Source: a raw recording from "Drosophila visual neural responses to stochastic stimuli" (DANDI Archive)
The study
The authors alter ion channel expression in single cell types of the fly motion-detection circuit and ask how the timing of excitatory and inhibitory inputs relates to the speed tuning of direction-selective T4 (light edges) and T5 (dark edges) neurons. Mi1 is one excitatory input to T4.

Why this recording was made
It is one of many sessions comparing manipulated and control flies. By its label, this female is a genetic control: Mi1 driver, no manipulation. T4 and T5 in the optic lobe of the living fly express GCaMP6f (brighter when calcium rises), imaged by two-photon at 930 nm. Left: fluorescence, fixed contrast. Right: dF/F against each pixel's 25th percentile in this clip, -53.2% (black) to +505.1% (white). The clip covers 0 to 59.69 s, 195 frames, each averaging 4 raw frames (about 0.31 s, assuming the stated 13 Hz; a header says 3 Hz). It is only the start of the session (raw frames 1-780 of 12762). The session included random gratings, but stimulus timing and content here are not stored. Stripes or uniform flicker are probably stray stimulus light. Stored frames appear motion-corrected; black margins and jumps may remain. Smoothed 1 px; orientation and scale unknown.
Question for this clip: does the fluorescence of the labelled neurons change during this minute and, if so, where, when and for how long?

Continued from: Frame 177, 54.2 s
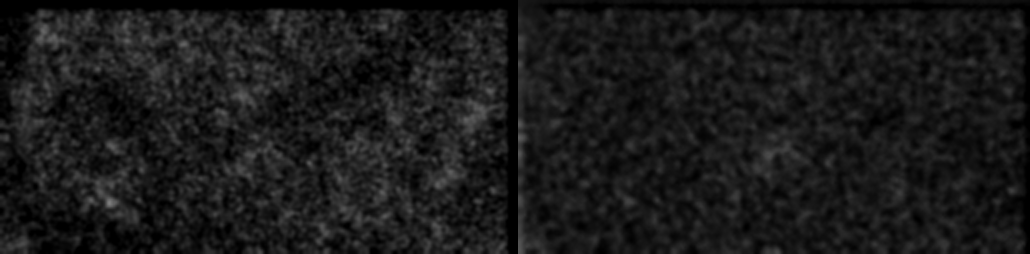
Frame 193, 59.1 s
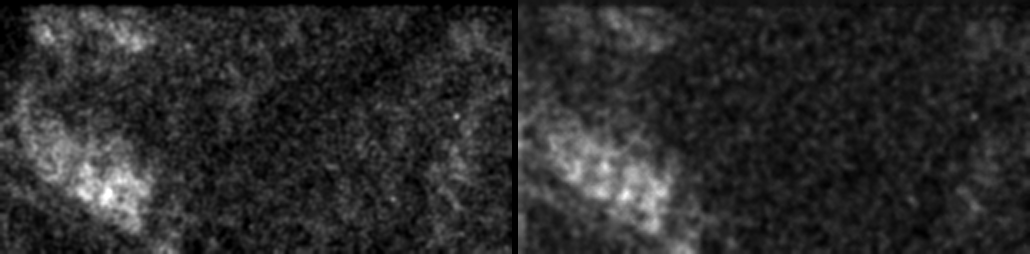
T4 and T5 enter a fifth episode of calcium activity after a few seconds near rest, and it unfolds like the first. The faint middle group flickers on until about 54.8 s and has gone by 55.1 s. A strip near one margin rises weakly by 56.6 s, at the site that opened the first and third episodes and about 24 s after the latter. By 57.5 s several separated groups are moderately active on both sides of the neuropil, while the diffuse brightness of the field returns. By 58.2 s one rounded group has become an arch of neurites, and others spread or fade. From 58.5 s a compact set at the margin where the first two waves began brightens strongly, and by 59.1 s it has become a broad oblique band with bright foci inside it, while the opposite groups are nearly at baseline.

These opposing changes argue against stray light or a whole-tissue shift as their cause. Scattered early activity probably means edges at several visual positions, or differently tuned groups responding, before stronger drive reaches the band's columns. The same order at the same sites points to a repeated stimulus, with the first direction of motion restored. The clip ends within a second, so this episode's duration cannot be measured.

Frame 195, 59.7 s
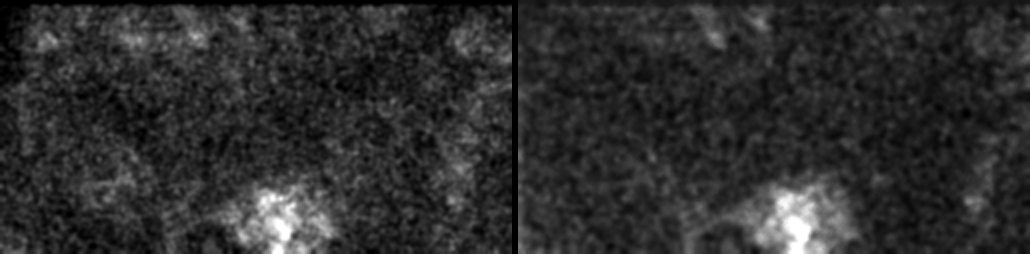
The fifth calcium wave passes through three sets of T4/T5 neurites in 0.6 s and is still strong when the clip ends. By 59.4 s the broad oblique band has dimmed to a moderate glow, while an arch with short prongs brightens at its leading end. By 59.7 s the band is almost at baseline and a compact group beyond the arch reaches the top of the dF/F scale. Across the quiet gap, a weaker patch also moves along, becoming two thin processes further on, so the paired advance returns, as a doubly mapped edge would predict. A faint far-side group is weakly active in place. This sequence retraces the first wave about 48.6 s later.

The labelled neurons therefore do change: five travelling episodes begin about 10 to 14 s apart. The first two and the fifth sweep one way, the third and fourth the other way along a neighbouring band, and each complete sweep crosses the field in about 2 s. So regular a reversal and repeat points to a programmed moving stimulus, and two other control flies show sweeps at similar times with the same kind of reversal. Neighbouring bands for opposite directions fit layers of oppositely tuned T4/T5 neurites. Without the stimulus record, speed tuning cannot be read from this control.

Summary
T4 and T5 compare differently timed inputs from neighbouring points in visual space, so a suitably moving edge should raise their calcium column by column. In this control fly, GCaMP6f was near rest from about 4.6 to 8 s. Five episodes followed: about 8-15 s, 21.8-25.2 s, 32.3-38 s, 44.9-51 s (a weak remnant to about 54.8 s), and from about 56.5 s until the clip ended. In each, activity passed between adjoining groups of neurites, many peaking for under a second, and each complete sweep crossed the field in about 2 s. The first, second and fifth sweeps ran one way; the third and fourth ran the opposite way along a neighbouring band. The fifth retraced the first 48.6 s later.

A diffuse brightness of about 20% also covered the field from about 9 to 25 s and 33 to 50 s and was returning at the end. It is nearly equal over dim and densely labelled places, so it is probably stray screen light. It rises around the first sweep of each pair and drains after the second, as if a light edge brightened the screen and a dark edge, moving the same way, darkened it again.

A programmed moving stimulus that reverses is the likeliest cause: two other control flies show sweeps at similar times that also reverse. T4 and T5 share the label and stimulus timing is missing. All times assume 13 Hz.

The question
Yes, fluorescence changes, and the movie answers where, when and for how long fairly clearly in the image, but only partly in anatomical terms. The four complete episodes last roughly 3.5-7 s; the fifth is cut off. The quiet frame at 26.5 s contrasts with local activity at 12.9 s (lingering groups), 45.2 s (a broad oblique group with the other half silent) and 59.7 s (a compact group at the top of the dF/F scale). Groups rise while others fall, which rules out stray light or tissue movement as the main cause of the local signals; stray light probably does explain the diffuse plateau, so the pauses at 16-21 and 39-44 s are not dF/F baseline. A jump at 46.2-46.5 s hides part of one sweep. Neuropil, layer and cell type remain unresolved.

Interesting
1. Opposite sweeps use different neighbouring bands: maps of peak activity match between sweeps of one direction (correlation 0.68 for the first two, 0.46 for the third and fourth) but not between directions (-0.14 to -0.27). From other work, each preferred direction has its own lobula plate layer (PMC5582866), so this is probably direction selectivity seen directly. Sure of the reversal, moderately sure of the layers. Test: present the same edge in four directions with recorded timing and map preferred direction pixel by pixel.

2. Two separated groups often advance together (10.5-11.4, 22.5-23.1, 45.5-46.8 and 59.1-59.7 s). They may be two maps of the same visual positions. Moderately sure of the pairing, unsure of its meaning. The two same-direction sweeps of a pair may be a T4 and a T5 response. Test: map receptive fields at both sites, with T4 and T5 labelled separately and single light or dark edges.

3. Small groups stay active for several seconds without recruiting neighbours (15.4-20.6 and 40.0-44.6 s), both between the two sweeps of a pair, when the field glow is high. A steady light level or a stopped edge may drive them; spontaneous input is possible. Moderate confidence that they are activity, low on cause. Test: hold the screen bright or dark with no motion and look for repeats at the same sites.

